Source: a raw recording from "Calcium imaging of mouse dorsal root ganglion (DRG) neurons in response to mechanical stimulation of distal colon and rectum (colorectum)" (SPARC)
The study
Colorectum, spinal nerves and attached DRGs (T12 to S1) were kept in 32–34°C Krebs solution. The collection was made to characterise colorectal afferents' responses to acidic hypertonic solution and inflammatory soup, and to map where these neurons lie. Distension (15 and 60 mmHg) and mucosal shear (20–30 ml/min) came first.

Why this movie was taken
One recording of many, not chosen for what it shows. It films the L1 DRG of a female mouse, 16 weeks, zymosan group (not explained in the record). The file name indicates mucosal shear, fluid flow along the colorectal lining; "Lyr1" is not explained. VGLUT2 sensory neurons express GCaMP6f, brighter when calcium rises; only a small share of a ganglion's neurons serve the colon. Widefield. Top: fluorescence, reduced in size. Bottom: same field, aligned, showing rise over baseline relative to surroundings (black none, white 4%), lightly smoothed; it hides field-wide changes, and focus shifts, movement or debris can light it up. Rings or crescents are probably dust. 175 frames, 0 to 34.8 s, about 0.2 s apart, one in 12 of 2100 kept, so brief events can be missed. Stimulus onset and scale are not recorded; the record's pixel size and frame rate do not fit this file.

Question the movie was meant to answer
Do any neurons in this ganglion change calcium during the mucosal shear recording, and if so where and when?

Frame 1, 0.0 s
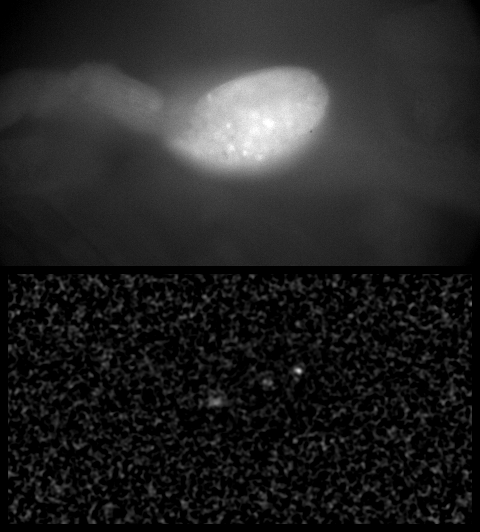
The L1 dorsal root ganglion holds the cell bodies of sensory neurons, each sending one axon branch to the periphery and another to the spinal cord. The oval ganglion narrows into a dimmer trunk of axons, either spinal nerve or dorsal root; the frame does not say which. A few of its neurons probably end in the colorectum: tracing from mouse distal colon labels far fewer cells at T13-L1 than at L6 [PMC11263295]. When fluid shear deforms such an ending, mechanically gated channels can depolarise it; spikes travel up the axon and, on invading the soma, open voltage-gated calcium channels. GCaMP6f reports that calcium. In mouse lumbosacral ganglia it followed single spikes up to about 4 Hz, and above that its level only ranks firing roughly [PMC6513768]. The recording asks which somata, if any, respond to flow over the mucosa.

Most of the ganglion is at its baseline now. The somata that stand out in raw fluorescence, mainly in its lower half, need not be active: steady brightness also reflects expression, resting calcium and depth. The map instead picks out one compact spot toward the end away from the trunk, with a fainter one nearer the centre and a diffuse one toward the trunk side. All three lie within the ganglion and may be neurons with calcium already raised. With stimulus onset unknown, they could be spontaneously active or already driven, and a slight shift of focus or position is not excluded.

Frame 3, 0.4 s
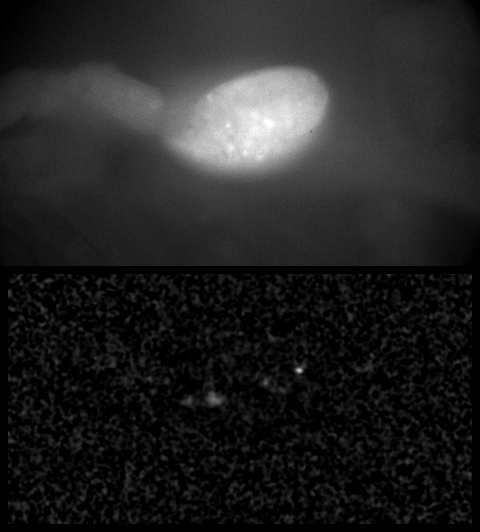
The same few sites stay above baseline while the rest of the ganglion remains quiet, so over 0.4 s no neuron clearly begins or ends a response. The compact spot at the end away from the trunk persists about as strongly as before. If it is a soma, that could be continued firing or simply the slow clearance of calcium and GCaMP6f's own decay after an earlier burst; this interval is too short to tell them apart.

Toward the trunk, the diffuse patch also holds, and a weaker one now shows beside it, nearer the ganglion's tapering end, in two successive frames. It could be another neuron gaining calcium, but the map's background noise fell at the same time, so it may only have become easier to see. The blurred outlines suggest deeper, out-of-focus cells or a small shift of tissue. The faint central signal lies close to the bright somata, where slight movement could mimic a calcium rise.

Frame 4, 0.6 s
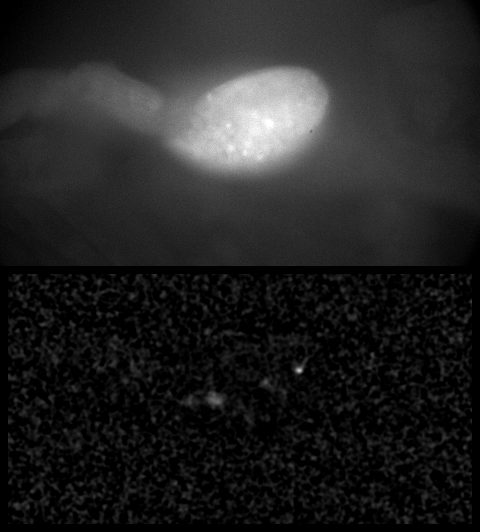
The neuron-like site at the end away from the trunk still holds its raised signal, and a short, thin extension now runs from it toward the ganglion's far edge. A hint of this extension was present at 0.4 s, so it strengthened rather than appeared from nothing. If the spot is a soma, the extension could be its stem axon, where spikes also admit calcium. It is barely above background, though, and a fine fibre or vessel could look similar. The spot itself did not clearly rise, so there is no new burst to report.

The diffuse patches toward the trunk persist, and the faint central site is slightly weaker than at the start. Among the bright lower somata, a weak streak lies beside a patch emptied of the usual background flicker. Such a neighbouring gain and loss would suggest moving tissue, but the ganglion stays in place throughout these first frames, so sideways movement is a poor explanation. Weak signal near the noise, or a shadow from something above the ganglion, fits as well, and neither shows that neurons are firing there.

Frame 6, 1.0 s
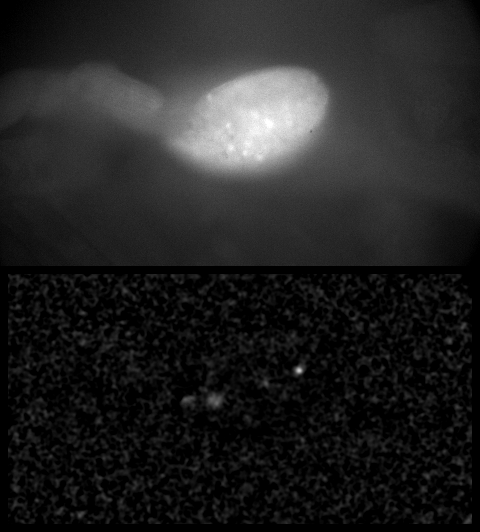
The neuron-like site at the end away from the trunk keeps its raised signal through a full second, now as a rounder spot, while its thin extension, still present at 0.8 s, has gone. A stem axon can clear calcium faster than its soma because it has more membrane for its volume, so the loss alone does not exclude an axon. But the extension was always close to background, so my stem-axon suggestion stays a guess. The streak among the bright lower somata has faded and the central site has weakened over the same second. The ganglion has not moved, so these losses are not a tissue shift relaxing; the central site's slow fade could be calcium clearing from a weakly active cell, or slow focus drift.

The compact spot stays as strong as at the start, which fits a neuron with sustained raised calcium, though without a visible onset or decay. Of the two diffuse patches toward the trunk, the one nearer the tapering end is slightly better defined, but this is too small a change to call firing. No new response has clearly begun.

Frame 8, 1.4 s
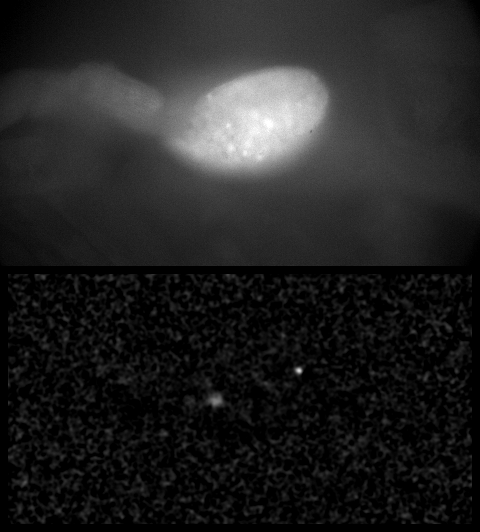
One of the weak signals toward the trunk, the patch nearer the tapering end, almost drops out of view, yet neither neuronal recovery nor tissue movement explains it securely. It held its strength through 1.2 s, then weakened sharply by 1.4 s. GCaMP6f can fall over a few tenths of a second after a brief burst, but the underlying fluorescence dips only slightly, and a blurred patch so near the noise can seem to vanish. The ganglion has kept its place throughout, so a shift of the whole tissue is unlikely. The faint central site also continues its slow decline toward the noise.

The larger diffuse patch beside the weakened one persists, as does the compact neuron-like site at the end away from the trunk. Their steadiness makes them the better candidates for neurons with raised calcium, the compact site above all because it is soma-sized. Neither has yet shown the onset or decay that would demonstrate a response to shear.

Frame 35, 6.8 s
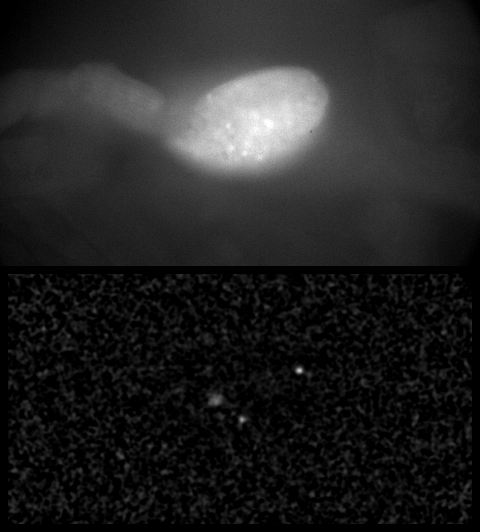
One of the bright lower somata is firing in bursts, the clearest neuronal activity so far. Its calcium leaves baseline at about 2.2 s, peaks at 3.0 s and clears by about 5 s, rises weakly again at 5.6 s, and is climbing a third time at 6.8 s. The first rise comes while the ganglion is still, so movement beside a bright cell cannot have made it. Its rise within a second and slower fall fit a train of spikes opening calcium channels, followed by clearance. Since nothing else has visibly changed by 2.2 s, this burst is probably spontaneous.

From about 6 s the ganglion begins a slight rocking, perhaps a pull passed along the attached nerve as flow starts. The blurred patch nearer the tapering end, strong at 5.4 and 6.4 s and lost at 5.8 and 6.8 s, is starting to flicker with that motion and is not convincing as a neuron.

The compact site away from the trunk stays raised throughout, as does the larger diffuse patch. Leftover calcium from one earlier burst is now unlikely for the compact site; sustained firing, or a baseline set below its usual brightness, fits better.

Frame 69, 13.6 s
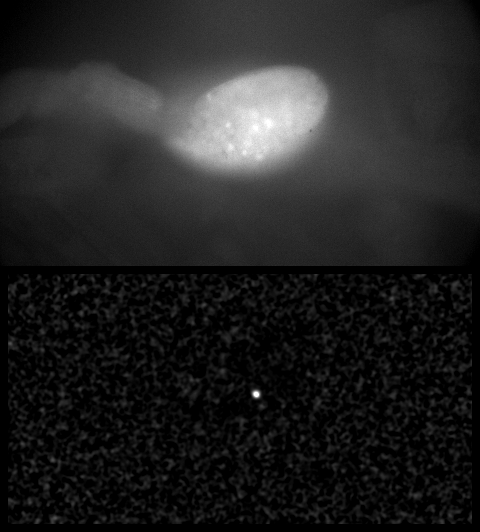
At least three neurons are active in this interval, and the strongest is a single cell near the centre of the ganglion. Its calcium leaves baseline at about 7 s, nears the top of the map's range by about 8.2 s and stays there to 13.6 s. Because GCaMP6f usually falls within a second, repeated spikes probably keep its calcium channels opening, though slow clearance after a large burst is possible and saturation could hide a partial decline.

Two other cells fire in bursts. The lower soma peaks at 7.2 s and clears by about 10 s. A trunk-side neuron, toward the upper margin from the central one, gives rises at 8.2, 9.8 and 11.2 s, the last the strongest, each quick to rise and slower to fall. The compact site away from the trunk holds to about 9 s, then fades nearly to background by 13.6 s while a weaker neighbour appears beside it.

The ganglion now rocks every 1.2 to 1.4 s, and the blurred patches toward the trunk flicker with it. None of these soma-sized signals follows every beat. The central rise begins within about a second of the rocking, so flow may drive both, but that is timing, not proof.

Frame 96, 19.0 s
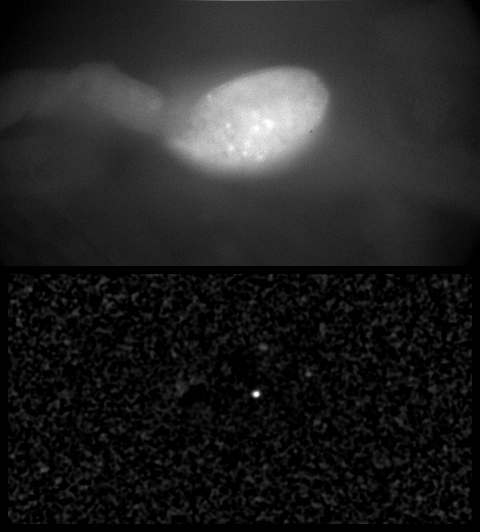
The central neuron still holds its strong calcium rise, fixed in place and at or near the top of the map's range from 13.6 to 19.0 s. More than 11 s after onset, clearance from a single burst is now less likely. Repeated firing fits better, as in a slowly adapting afferent under continuing flow or a spontaneously active cell; saturation still hides its true time course.

The trunk-side neuron fires once more, rising from about 16.2 s, peaking at 16.6 s and recovering by about 18 s, so it works in separate bursts while the central cell stays raised. A faint companion just beside the central cell brightens at 17.6 s and fades by 18.2 s; it could be a second small cell giving a few spikes, but one appearance is weak evidence.

The blurred patches toward the trunk swap gain and loss about every 1.5 s as the tissue rocks, which is not firing. A dim spot near the ganglion's upper margin appears from about 15.5 s. The early compact site partly returns at 14.4 to 17.6 s and then gives way to its neighbour nearer the far edge. These could be weakly active neurons or slow drift.

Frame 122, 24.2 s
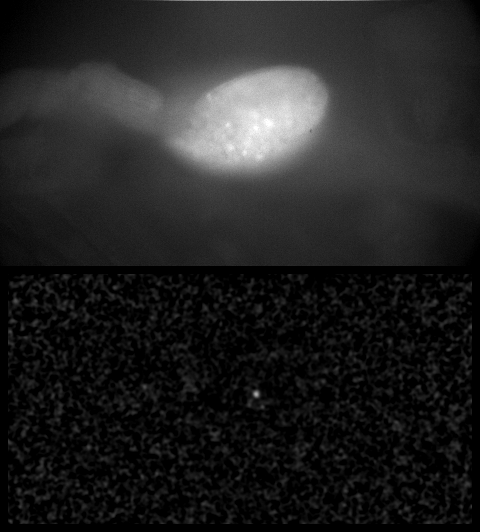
The central neuron's calcium has partly fallen, in a step followed by a shelf. Its signal stays near the top of the map's range until about 22.2 s, drops to roughly half of it within a second, and then holds near that level to 24.2 s. The tissue still rocks, yet the neuron keeps its place through each beat, so a real decline is likelier than movement, though slow focus drift is not excluded.

The quick first fall suggests that firing has dropped, with removal now outpacing calcium entry. Adaptation of its ending, weaker flow or waning spontaneous activity could each do this; the rocking continues, so if it marks flow, the flow has not stopped. The shelf may be slower firing. Slow release from mitochondria would also fit: in isolated rat sensory neurons, a shoulder on the falling side of a calcium rise is read as mitochondrial buffering [PMC3481352].

The dim spots near the upper margin and at the far end fade by about 22 to 23 s. A faint smudge is just appearing beside the central neuron, where the companion showed at 17.6 s, so a separate small cell there becomes more plausible.

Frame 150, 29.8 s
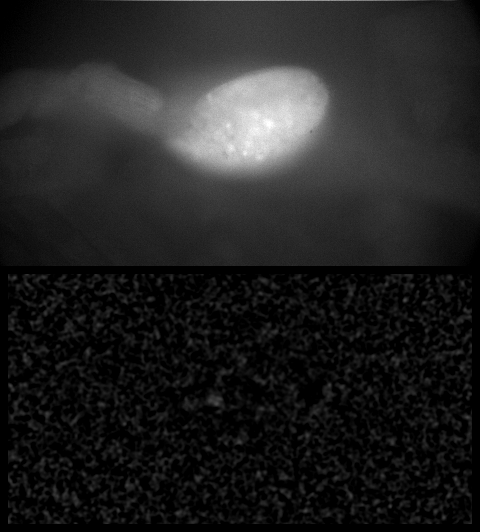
The central neuron's calcium has returned to background, ending a rise that began near 7 s. The shelf seen at 24.2 s lasts to about 25.6 s and then falls away by about 28 s, and the site stays flat to 29.8 s. A drifting patch of signal loss passes close by and could mask a weak remainder, but the neuron does not reappear once that patch moves toward the end away from the trunk. Firing has probably stopped or become sparse, letting membrane pumps and stores clear the calcium. The rocking ends just after 27 s, so the decline had started about five seconds before the motion stopped; adaptation or waning spontaneous activity explains that better than flow ending.

The companion beside the central cell brightens briefly at 24.4 and 26.0 s, at the same place as before, so a second, sparsely firing cell there is now likely.

The trunk-side neuron gives another short burst, rising from 29.0 s, peaking at 29.4 s and nearly gone by 29.8 s. The ganglion has been still for about two seconds, so rocking cannot explain it, and the cell plainly fires without that motion.

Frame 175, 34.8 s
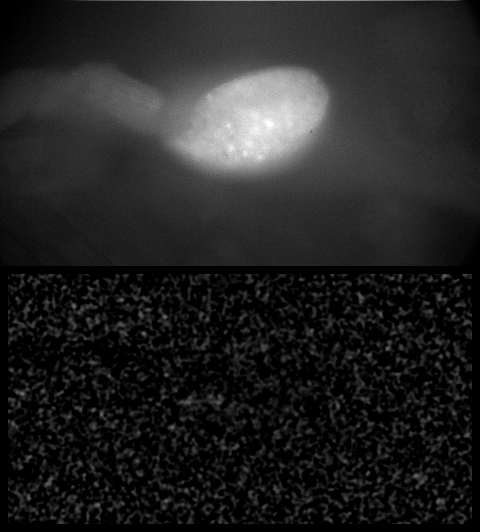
The central neuron shows no second burst and stays close to its calcium baseline to the end, as expected if its firing has stopped or become sparse. The trunk-side neuron is also quiet after its burst at 29.4 s.

Toward the trunk, the blurred patch of 29.8 s dims, then becomes a brighter, more compact spot from about 33.2 s, holds until about 34.4 s and weakens. A soma with raised calcium could do this. However, the regular rocking has stopped and the ganglion now makes a small, slow shift from about 33.5 s, and a neighbour nearer the tapering end brightens in the same second. Slow drift therefore remains the likelier cause; rising noise at 34.8 s exaggerates their final loss. A weak signal among the lower somata from about 31 to 33 s is too close to the noise to count.

The recording therefore supports one strong, sustained responder, from about 7 to 28 s, and two neurons firing in short bursts, with a few weaker candidates. So few active cells fits sparse colonic innervation, but bursts before the rocking and after it show that some activity is not tied to it. Without stimulus timing or a tracer from the gut, neither colonic origin nor a shear response is shown.

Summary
Sensory neurons in the ganglion carry signals from the periphery. Spikes reaching a soma open voltage-gated calcium channels, and GCaMP6f reports the calcium. Here most neurons stay at baseline and a few change. One near the centre rises from about 7 s, reaches some 5% above its surroundings in the blurred raw signal by 8 s, and stays there until about 22 s. It then drops partway within a second, holds a shelf to about 25.6 s and is back near baseline by 28 s. This favours sustained firing over clearance from one early burst, though spikes were not measured. One of the bright lower somata bursts at 3.0, 5.6 and 7.2 s, and a trunk-side neuron at 8.2, 9.8, 11.2, 16.6 and 29.4 s. A compact site away from the trunk is raised from the start, fades between about 9 and 14 s and partly returns until 17.6 s. The ganglion rocks every 1.2 to 1.6 s from about 6 to 27 s; blurred patches toward the trunk flicker with it and are not convincing neurons.

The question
Partly answered. Three neurons very probably change calcium: the central one (7 to 28 s), the lower soma (2 to 10 s) and the trunk-side cell (8 to 18 s, and 29.4 s). Movement is an unlikely cause: the lower soma's first burst comes before the rocking, the trunk-side cell's last comes after it, and none follows each beat. A companion beside the central cell (17.6, 24.4 and 26.0 s) and the compact site are weaker candidates. Rocking occupies about the same 6 to 27 s in two other shear recordings, one of this ganglion, whereas two distension recordings of this ganglion show steps instead, so it probably marks the flow. The central cell then starts within about a second of flow. But its site also shows a long rise in one of those distension recordings, not matched to the steps, so shear is not shown to drive it, and nothing marks these cells as colonic.

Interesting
1. The central neuron rises soon after the rocking begins but starts to fall about 5 s before it ends. This could be slowly adapting firing, or a spontaneous long discharge that happened to coincide; the timing is fairly certain, the cause is not. Log flow, repeat it many times and compare with no-flow runs. The shelf near 23 to 25.6 s resembles mitochondrial buffering in isolated sensory neurons [PMC3481352]; record spikes from its axon, then block mitochondrial uptake.

2. The lower soma and the trunk-side neuron fire short bursts, some outside the rocking. The trunk-side site also gives brief rises in both distension recordings of this layer, so it is probably active on its own, and flow or pressure may at most change its rate. Count its bursts in all 2100 frames against long rest recordings, with saline controls since this animal is in the zymosan group.

3. The compact site is already raised when this recording and two distension recordings of the same layer begin, and fades in each; in the other shear recording of this ganglion it rises strongly from about 7 s instead. It is probably a real neuron whose early signal is ongoing activity or a reaction to the start of illumination; confidence is low. Start illumination well before recording, and use retrograde tracer from the colorectum to show whether any of these cells serve the gut.

